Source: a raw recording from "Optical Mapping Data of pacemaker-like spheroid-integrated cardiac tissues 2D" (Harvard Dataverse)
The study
Engineered neonatal rat ventricular cardiomyocyte tissues (sink) were joined to pacemaker-like spheroids (source) and imaged by calcium optical mapping. A companion set holds 2D tissues with different source/sink pairings; this file is from the 3D set. Two 3D samples were each recorded four times.

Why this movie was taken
It is the fourth recording of one tissue, S4_20u, begun about 134 s after the first, so it is a repeat and not a new condition. The tissue is a rectangular frame with three openings and a neck and tab at right (inferred spheroid site). Genetic modification, treatment, indicator and the meaning of "20u" are unknown. Left: raw fluorescence, gamma 0.8. Right: dF/F of the same field, black 0 to white 0.22, brighter meaning higher calcium. 400 frames, 10 ms apart, each averaging 2 camera frames, cover 15 to 19 s of a 30 s recording at 200 Hz. No stimulus is recorded (inferred unpaced). Cropped; scale unknown. dF/F is smoothed and uses a running 3 s 10th-percentile baseline. There is no motion correction, so movement can alter dF/F at edges; glow outside the tissue is probably scattered light.

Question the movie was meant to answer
Does calcium change in the tissue during this excerpt, and if so where, when and in what spatial order?

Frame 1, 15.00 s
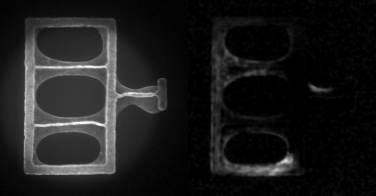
This tissue is an engineered sheet of neonatal rat ventricular cardiomyocytes, shaped into a frame of side rails, end rails and two cross-struts, with a neck and tab where the pacemaker-like spheroid was probably joined. In cardiac tissue generally, an action potential opens L-type calcium channels, the entering calcium releases more from the sarcoplasmic reticulum, and gap junctions pass depolarising current to neighbours. SERCA and sodium-calcium exchange then clear the calcium. A small source must supply enough current to excite the much larger sink, so the recording asks whether, where and in what order the frame's cells activate without a recorded stimulus, and whether activity starts at the neck.

At this moment calcium is uneven. It is highest in the lower end rail, especially at its corner with the neck-bearing rail, and modestly raised along the opposite rail and parts of the struts, while most of the neck-bearing rail sits near baseline. The cells are therefore not all in the same phase: a wave is probably either arriving or recovering, and one frame cannot give its direction. The streak along one edge of the neck may be local calcium or contraction shifting a tissue edge, so it does not yet identify the spheroid as the driver.

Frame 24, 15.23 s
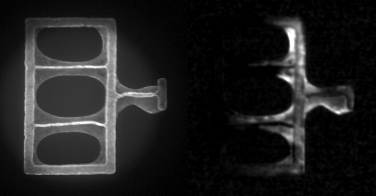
A new beat starts at the neck and spreads into the frame while the previous one finishes in the lower corner. Calcium rises first along one flank of the neck, at its waist, strengthens toward the junction with the rail, and reaches the neck's other half by 15.08 s. By 15.12 s it fills the neck and tab and enters the rail. It then enters both strut roots by about 15.16 s, climbs the rail to the upper corner by about 15.20 s and is turning into the upper end rail by 15.23 s, while the opposite rail stays quiet. This orderly advance fits gap-junction-coupled excitation triggering calcium release cell by cell.

The growing, spreading streak is therefore mainly calcium, not just motion, and the earlier signal in the opposite rail was recovery. The lower end rail was not simply recovering: its neck-side corner is still being activated at about 15.02 s, and from there a second front climbs the neck-bearing rail and meets the new one beside the lower strut near 15.18 s. That front is probably the tail of the previous beat. A pacemaker-like source in the neck is the likely driver, though the tab does not visibly lead, and re-entry remains possible.

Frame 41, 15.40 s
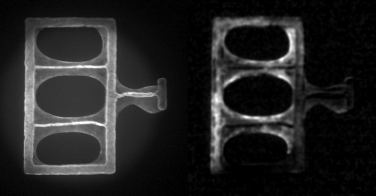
The beat crosses the sink by parallel routes and reaches the far rail, while the neck, which fired first, recovers. The lower strut leads, with calcium near its far end by about 15.26-15.29 s, and the upper strut and upper end rail follow. The far rail lights beside the lower strut at about 15.32-15.34 s, then activation spreads both ways along it. A second front turns the upper corner by 15.37 s, and the gap between them fills by 15.40 s. The fronts probably meet there and extinguish, since each runs into refractory cells.

The rail beside the upper strut stays dark for tens of milliseconds after that strut is active. This may be source-sink mismatch, with a thin strut supplying too little current to charge a wider rail quickly, though smoothing limits the timing.

The neck dims as its cells clear calcium. Most of the lower end rail remains dark, although it was high at 15.00 s, so it is probably activated last, via the far rail. That path could support re-entry, but does not show it.

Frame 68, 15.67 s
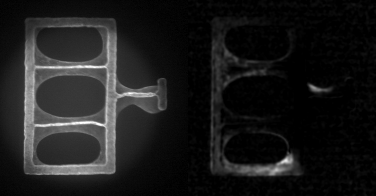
The lower end rail is activated last, and the neck starts the next beat before that wave is finished. Calcium turns the far lower corner by 15.44 s, runs along the end rail and reaches the neck-side corner at about 15.58-15.62 s. Meanwhile the struts and other rails dim as their cells clear calcium. This crossing takes longer than the strut crossing, perhaps because the cells ahead are only partly recovered.

Below the lower strut, the earlier direct front ends at a fixed edge short of this corner until about 15.58 s. The corner had probably fired late in the previous beat and was still refractory, so its cells were reached the long way round.

The same neck flank relights faintly at 15.62 s and clearly at 15.67 s, while the rail between it and the corner is dark. This favours a local pacemaker over re-entry, although dim conduction is not excluded. The pattern resembles 15.00 s, suggesting a cycle near 0.67 s.

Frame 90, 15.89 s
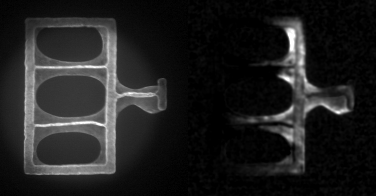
The neck has driven a second beat along nearly the same route as the first. Calcium strengthens along the leading flank from its waist toward the junction, spreads into the neck's other half by 15.74 s, then fills the tab and enters the rail by 15.78 s. It climbs to the upper corner and enters both struts by 15.85-15.89 s. Each landmark falls about 0.66 s after its counterpart, supporting a regular cycle of roughly 90 beats per minute. The tab again follows, so the earliest visible cells are in the neck, not the tab.

The previous wave also continues past the neck-side lower corner and up the rail by 15.74-15.78 s, while the rail beside the lower strut is still dim. The two signals join by about 15.83 s, probably as a collision between refractory cells, just as in the first beat. Because the neck flank fired about 30 ms before the old wave even reached the outer part of that corner, a local pacemaker is further favoured, though hidden conduction remains possible.

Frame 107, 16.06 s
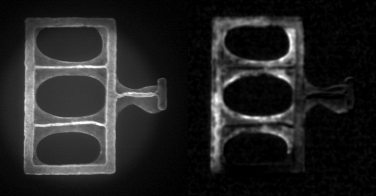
The second beat crosses the sink by the same routes and with the same timing as the first, so the conduction pattern is reproducible. Calcium reaches the far end of the lower strut by about 15.92 s, but the adjoining far rail lights only at about 15.98-16.00 s. This pause, not singled out in the first beat, resembles the one at the upper strut and strengthens the source-sink idea: cells in a narrow strut probably need extra time to charge the wider rail.

From there calcium spreads both ways along the far rail. A second front turns the upper corner by 16.03 s, and the gap beside the upper strut fills by 16.06 s, again about 0.66 s after its counterpart.

The neck's cells clear calcium meanwhile. Below the lower strut, activation again stops short of the neck-side corner, which the old wave had recently excited. The lower end rail is still dark, with the front now at its far corner, so that late region appears to repeat from beat to beat.

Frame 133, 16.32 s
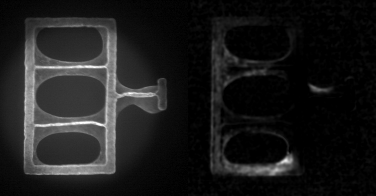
The second beat ends as the first did: the lower end rail is excited last, and the neck fires again before that wave is finished. Calcium rounds the far lower corner by about 16.10 s, runs along the end rail and reaches the neck-side corner at about 16.23-16.28 s, each about 0.66 s after its counterpart. Elsewhere cells clear calcium in roughly the order they were activated: the neck reaches baseline first, then its rail, while the far rail is still raised.

The blocked front below the lower strut stays at the same edge until the end-rail wave lights the corner beside it. A fixed stop fits conduction block better than slow creep; refractory cells could cause it, though a structural weak point there is possible.

The neck flank relights faintly at 16.28 s and clearly by 16.32 s, after a quiet gap and with the rail between it and the corner dark. This third regular firing further favours a local pacemaker, without excluding conduction too dim to see.

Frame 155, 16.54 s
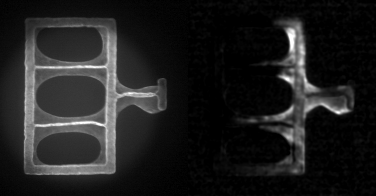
The neck drives a third beat into the frame along the same path, on the same cycle of about 0.66 s. Calcium grows along the leading flank toward the junction, appears in the neck's other half by 16.36-16.39 s, and enters the tab and rail by 16.43 s. It reaches both strut roots by 16.47 s and turns the upper corner by 16.54 s. The old wave again climbs from the lower corner and meets the new front at about 16.47 s, while the far rail's cells return to baseline, ready to be re-excited.

The two halves of the neck fire tens of milliseconds apart, although only a thin cord separates them. The struts are similarly split: the upper side of each lights before its lower side. In the upper strut, that first side is the one farther from the neck, so distance alone does not set the order; weak coupling across the cords is probable. The cords' weak dF/F may partly reflect their high resting fluorescence, so it does not prove their cells are inactive.

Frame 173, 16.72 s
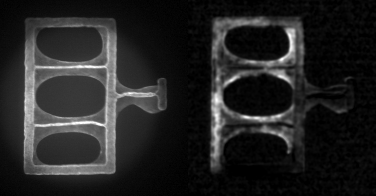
The third beat crosses the sink by the established routes, again about 0.66 s after the second, so these delays probably reflect the tissue's architecture rather than chance. Calcium reaches the far end of the lower strut by about 16.57-16.60 s, but the far rail beside it is only faint at 16.63 s and clear at 16.66 s. A second front turns the upper corner by 16.69 s, and the gap beside the upper strut fills by 16.72 s. The lower end rail again waits, with calcium just reaching its far corner.

In the upper strut, the side nearer the neck does not simply fill from its root. Its far part brightens by 16.63 s, soon after the first front passes along the other side, which suggests that excitation also crosses the cord. Coupling there would then be slow rather than absent. The thin web beside the upper opening shows one of the largest rises, in absolute fluorescence as well as dF/F, so its low resting fluorescence is not the whole explanation. Tissue movement may add to it, and without calibration it does not establish larger calcium transients.

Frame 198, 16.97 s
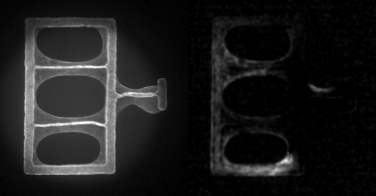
The third beat finishes in the lower end rail, and the neck starts a fourth before that late wave ends. Calcium rounds the far lower corner by about 16.76 s and reaches the neck-side corner at 16.89-16.93 s. The neck flank is faint at 16.93 s and clear at 16.97 s, with dark rail between it and the corner. This again fits a local pacemaker firing about every 0.65-0.66 s.

The repeats weaken my earlier suggestion that partial recovery slows the end rail: its cells fire once per cycle, so they recover for about as long as cells elsewhere. Weaker coupling, lower excitability or local geometry is more likely. Refractoriness still suits the block below the lower strut, because that front arrives only about 0.3 s after the corner last fired. The blocked edge stays fixed until the corner brightens beside it, while the cells behind it clear calcium.

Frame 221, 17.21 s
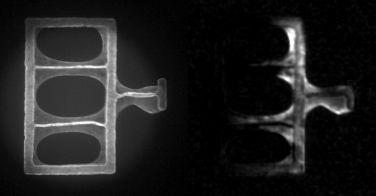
The neck launches a fourth beat into the sink, about 0.66 s after the third, and leaving the source is one of its slow steps. Calcium is already clear in the leading flank at 16.97 s and strengthens toward the junction by 17.02 s, yet the adjoining rail is only faint at 17.06 s and clear at 17.09 s. The rail then carries the wave to both strut roots by 17.13 s and round the upper corner by 17.21 s. Such a wait before rapid spread is expected where a small source must charge a larger sink, though smoothing could exaggerate it. It is not unique to the source: the flank takes about 70 ms to excite the rail, while in earlier beats the lower strut took nearly 80 ms to excite the far rail.

The rail's inner webs also lag. Beside the upper opening, the web brightens strongly only by 17.21 s, after the adjoining rail; on the neck-facing side of the upper strut, isolated patches at 17.09 s fill out only then. Weak coupling across the inner seam is probable.

The old wave again climbs from the lower corner and joins the new front near 17.14 s, while the leading half of the neck dims first.

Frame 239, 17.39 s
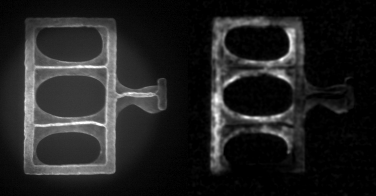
The fourth beat crosses the sink about 0.66 s after the third, and both struts hand over slowly to the far rail. Calcium reaches the far end of the lower strut by about 17.24-17.27 s, and the adjoining rail follows nearly 80 ms later, faint at 17.30 s and clear at 17.33 s. It lights first where the web lining the middle opening joins the rail. The upper strut's far end is active by 17.28-17.33 s, yet the rail beside it stays largely dark until fronts climbing from the lower strut and descending from the upper corner close in at 17.36-17.39 s. That wait, about 40-90 ms depending on the part of the strut end, is similar to the lower strut's. The upper strut may therefore be overtaken by those fronts before it can excite the rail; the rail shows no separate starting point there, but failure of the strut is not shown.

The strut's neck-facing side again brightens at its far part by 17.30 s rather than sweeping steadily from its root, supporting slow coupling across the cord.

The neck's cells have nearly cleared their calcium, while most of the lower end rail still waits for its late activation.

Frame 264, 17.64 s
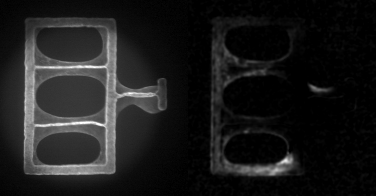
The fourth beat ends in the lower end rail, and the neck fires a fifth time before that late wave is finished, keeping the cycle near 0.66 s. Calcium rounds the far lower corner by 17.43 s, runs steadily along the end rail and reaches the neck-side corner at 17.56-17.60 s. The neck flank is faint at 17.60 s and clear at 17.64 s, with quiet rail between it and the corner, so a local pacemaker remains the best reading.

The web below the lower strut again keeps its activation edge fixed while its cells clear calcium. When the late wave lights the inner corner just beyond that edge, the web does not visibly re-brighten by 17.64 s. Its cells had fired about 0.4 s earlier and are probably still refractory, or poorly coupled to the corner.

Recovery follows activation order: the neck and its rail reach baseline first, while the far rail and the later-firing parts of the upper strut stay raised longer.

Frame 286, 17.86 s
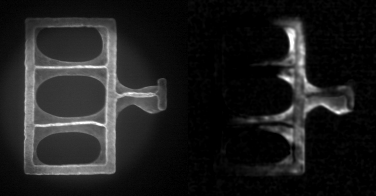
The neck drives a fifth beat into the sink, and within the neck excitation appears to run both ways from the leading flank. Calcium starts as a crescent at 17.64 s, strengthens toward the junction by 17.68 s, and trails more weakly toward the tab, which fills only by 17.75-17.79 s. If the spheroid sits in the tab, its cells do not visibly lead. Faint lines along the cord and tab edge at 17.64 s could be edge motion, or weak early activity there.

The neck's other half follows by 17.71 s, with the rail just beginning to respond. Both strut roots are active by 17.79 s, and the upper corner turns by 17.86 s, about 0.65 s after the fourth beat. The old wave climbing from the lower corner has joined the new front by 17.79 s. The far rail's cells have meanwhile cleared their calcium, so they are probably excitable again before this wave arrives.

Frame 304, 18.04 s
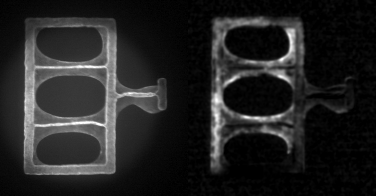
The fifth beat crosses the sink in the established order, again about 0.66 s after the fourth. Calcium reaches the far end of the lower strut by 17.89-17.92 s, but the adjoining far rail is only faint at 17.95 s and clear at 17.98 s. The upper strut's far end is active by 17.95 s, yet the rail beside it is still dark at 18.01 s. It fills by 18.04 s, as fronts from the lower strut and the upper corner close in and meet there. The rail has no starting point of its own beside the upper strut, but the incoming fronts arrive about when a handover as slow as the lower strut's would be due. Whether that strut could excite the rail alone therefore stays open.

The neck's cells have largely cleared their calcium, but thin lines still trace the cord and tab edges at 18.01-18.04 s. Similar lines preceded this beat, so they are probably edge motion as the tissue contracts, perhaps with some late-clearing calcium at the tab, which fired last in the neck. This weakens my suggestion of early activity there. The lower end rail still waits for the front at its far corner.

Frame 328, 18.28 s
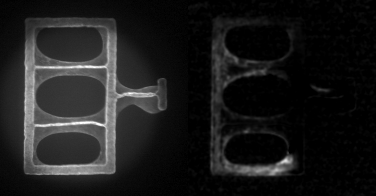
The fifth beat ends in the lower end rail, and the neck begins a sixth before that late wave finishes. Calcium rounds the far lower corner by 18.08 s, advances at a fairly even pace and lights the neck-side inner corner by 18.24 s. The neck flank is clear at 18.28 s, about 0.65 s after its last firing, with quiet rail between it and the corner, again favouring a local pacemaker.

On the neck-facing side of the upper strut, a dim middle stretch at 18.04 s fills by 18.08 s and then stays raised longest on that side. Excitation from the strut's two ends probably meets there, so these cells fire and recover last.

Thin lines along the cord and tab edge return at 18.24 s, when the neck's calcium is low but the frame is still recovering. This refines my contraction reading: relaxing tissue could be shifting those edges, though weak early neck activity is not excluded.

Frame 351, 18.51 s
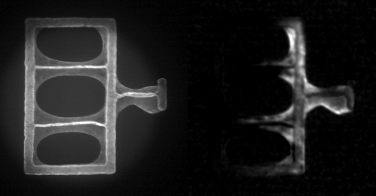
The neck drives a sixth beat into the sink, again about 0.65 s after the last, and excitation seems to reach the neck's second half by crossing its middle, cord included. Calcium starts partway along the leading flank at 18.28 s and strengthens toward the junction. By 18.36 s it appears faintly in the other half, beside the cord and before the tab fills or the rail responds, then spreads to that half's outer edge by 18.39-18.43 s. A detour through tab or rail is therefore unlikely. The crossing takes about 80 ms, and the front moves at a steady slow pace through the cord and just beyond it, without a jump in delay at the cord. This fits slow conduction across the whole middle of the neck better than a barrier at the cord itself. In cardiac tissue generally, electrical resistance is higher across cells than along them (PMC4217357), so cells aligned along the neck could explain it, though their alignment is unknown. The thin line along the cord precedes this activity, so it could still include weak early calcium as well as edge motion.

The rail is faint at 18.39 s and feeds both strut roots by 18.43 s; the wave reaches the upper corner by 18.51 s. The old wave climbs from the lower corner and joins the new front by 18.47 s, while the far rail's cells return to baseline.

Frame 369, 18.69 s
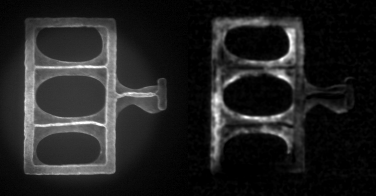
The sixth beat crosses the sink in the established order, about 0.65 s after the fifth. Calcium reaches the far end of the lower strut by 18.54-18.57 s and the adjoining far rail is faint at 18.60 s and clear at 18.63 s. At the upper strut, both sides are active at the far end by 18.60-18.63 s, yet the rail beside it is still dark at 18.66 s. It fills by 18.69 s, once fronts from the lower strut and upper corner close in.

At both struts the wave pauses where the thin web meets the thicker rail, which suggests the bottleneck is that seam rather than slow conduction along the strut. A larger rail load, weak coupling, or both could cause it. A faint line along the far rail at 18.63 s is probably edge motion, not early calcium.

The neck and its rail have largely cleared their calcium, while the web beside the upper opening stays high. Its larger dF/F could explain this without slower clearance. The lower end rail still waits.

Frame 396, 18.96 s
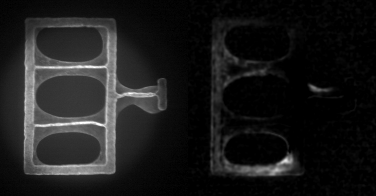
The sixth beat ends in the lower end rail, and the neck begins a seventh before that late wave finishes. Calcium rounds the far lower corner by 18.73 s and lights the neck-side inner corner by 18.91 s. The neck flank is faint then and clear at 18.96 s, with quiet rail between it and the corner. Seven neck onsets, averaging 0.66 s apart, best fit a local pacemaker, though conduction too dim to see is not excluded.

The web below the lower strut keeps its blocked edge while its cells clear calcium, and does not visibly re-brighten when the corner fires. The end-rail crossing takes roughly 0.18 s. Over matching lengths, the wave moves about 1.5 times more slowly here than along the upper end rail, in this beat as in the earlier ones, so the lower rail conducts less well. It fires last for two reasons: the wave arrives by a long route, then travels slowly. Weaker coupling, lower excitability or local geometry could slow it. Over the excerpt, calcium thus spreads repeatedly from neck to adjoining rail, struts and upper rail, far rail, then lower rail.

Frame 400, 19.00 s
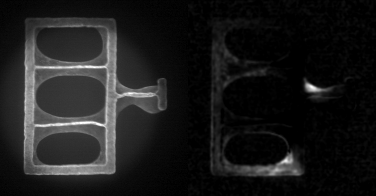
The neck is launching its seventh beat while the sixth is still expiring in the lower corner. Calcium strengthens steadily along the leading flank and reaches its junction with the rail by 19.00 s, when the other half of the neck first shows a faint signal beside the cord. The rail has not responded yet, consistent with slow handover across the cord and with a small source still charging a larger sink.

The late wave meanwhile spreads from the inner to the outer part of the neck-side corner. The rail between there and the neck stays dark, and the web below the lower strut does not re-brighten, so its cells are probably still refractory or poorly coupled.

The excerpt ends much as it began, after six full cycles near 0.66 s. The tissue thus shows stable, apparently spontaneous beating led by the neck flank. Whether spheroid cells generate that rhythm remains unproven, since their location is only inferred.

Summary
Neonatal rat cardiomyocytes in this tissue behave as an excitable network: firing cells probably pass current through gap junctions, and each newly excited cell raises and then clears its own calcium. One flank of the neck, at its waist, fired seven times between 15.00 and 18.96 s, about every 0.66 s (roughly 90 per minute), with no recorded stimulus. Each beat spread into the neck's other half, the tab and the adjoining rail, then into both struts and the upper end rail. The far rail lit beside the lower strut first, and fronts from there and from the upper corner closed beside the upper strut (15.40, 16.06, 18.04 s). The lower end rail fired last, because the wave reached it by a long route and then crossed it about 1.5 times more slowly than the upper end rail. That wave was still alive when the neck fired again. It then climbed the neck-bearing rail and joined the new front, where both probably died in refractory cells. Rate and route barely changed across the excerpt.

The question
Yes, calcium changes, and the movie answers when, where and in what order clearly. Frames at 15.00 and 19.00 s show the neck flank starting while the lower end rail finishes. Frame 17.21 s shows spread through the neck-bearing rail into both strut roots and round the upper corner. Frames 16.06 and 18.04 s, three cycles apart, show nearly the same pattern, with the far rail active and most of the lower end rail waiting.

The cause is answered only partly. A local pacemaker fits best: the rail between corner and neck is dark at each onset, and the neck fires about 30 ms before the old wave reaches the outer part of the corner. The three earlier recordings of this tissue show the same order. Across the four, the cycle shortens from 0.69 to 0.66 s while travel from neck to lower corner stays at 0.61-0.62 s, so the rate is not simply set by travel time over this path. Re-entry through tissue too dim to see is not excluded, and control spheroid cultures in related work can sustain rotors (PMC6864514). The spheroid's role is untested, because its position is inferred and the tab never visibly leads.

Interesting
1. Excitation waits nearly 80 ms where the lower strut meets the far rail, and about 70 ms where the neck meets its rail. The upper strut waits similarly, but other fronts reach the rail there first, so whether it can excite the rail alone is open. Source-sink mismatch or weak coupling at the seams could cause these waits. I am confident of the delays, less of their cause. Test: map voltage while pacing the upper strut alone, and stain connexin-43.

2. The front below the lower strut stops at the same edge every beat, and that web does not visibly re-brighten when the corner beyond it fires. I am confident of the edge. Refractory cells or a structural gap could explain it. Test: pace more slowly; a refractory block should disappear, a gap should persist.

3. The leading cells lie in the neck flank, and the far edge of the other half follows about 80 ms later, after a steady slow crossing of the neck's middle with no step at the cord. This could mean a displaced pacemaker and generally weak coupling across the neck; in engineered pacemaker spheroids, reduced coupling helps the source drive the sink (PMC6864514). I am fairly sure of the order, unsure of the source. Test: label the spheroid cells, then cut the neck or silence them optogenetically.

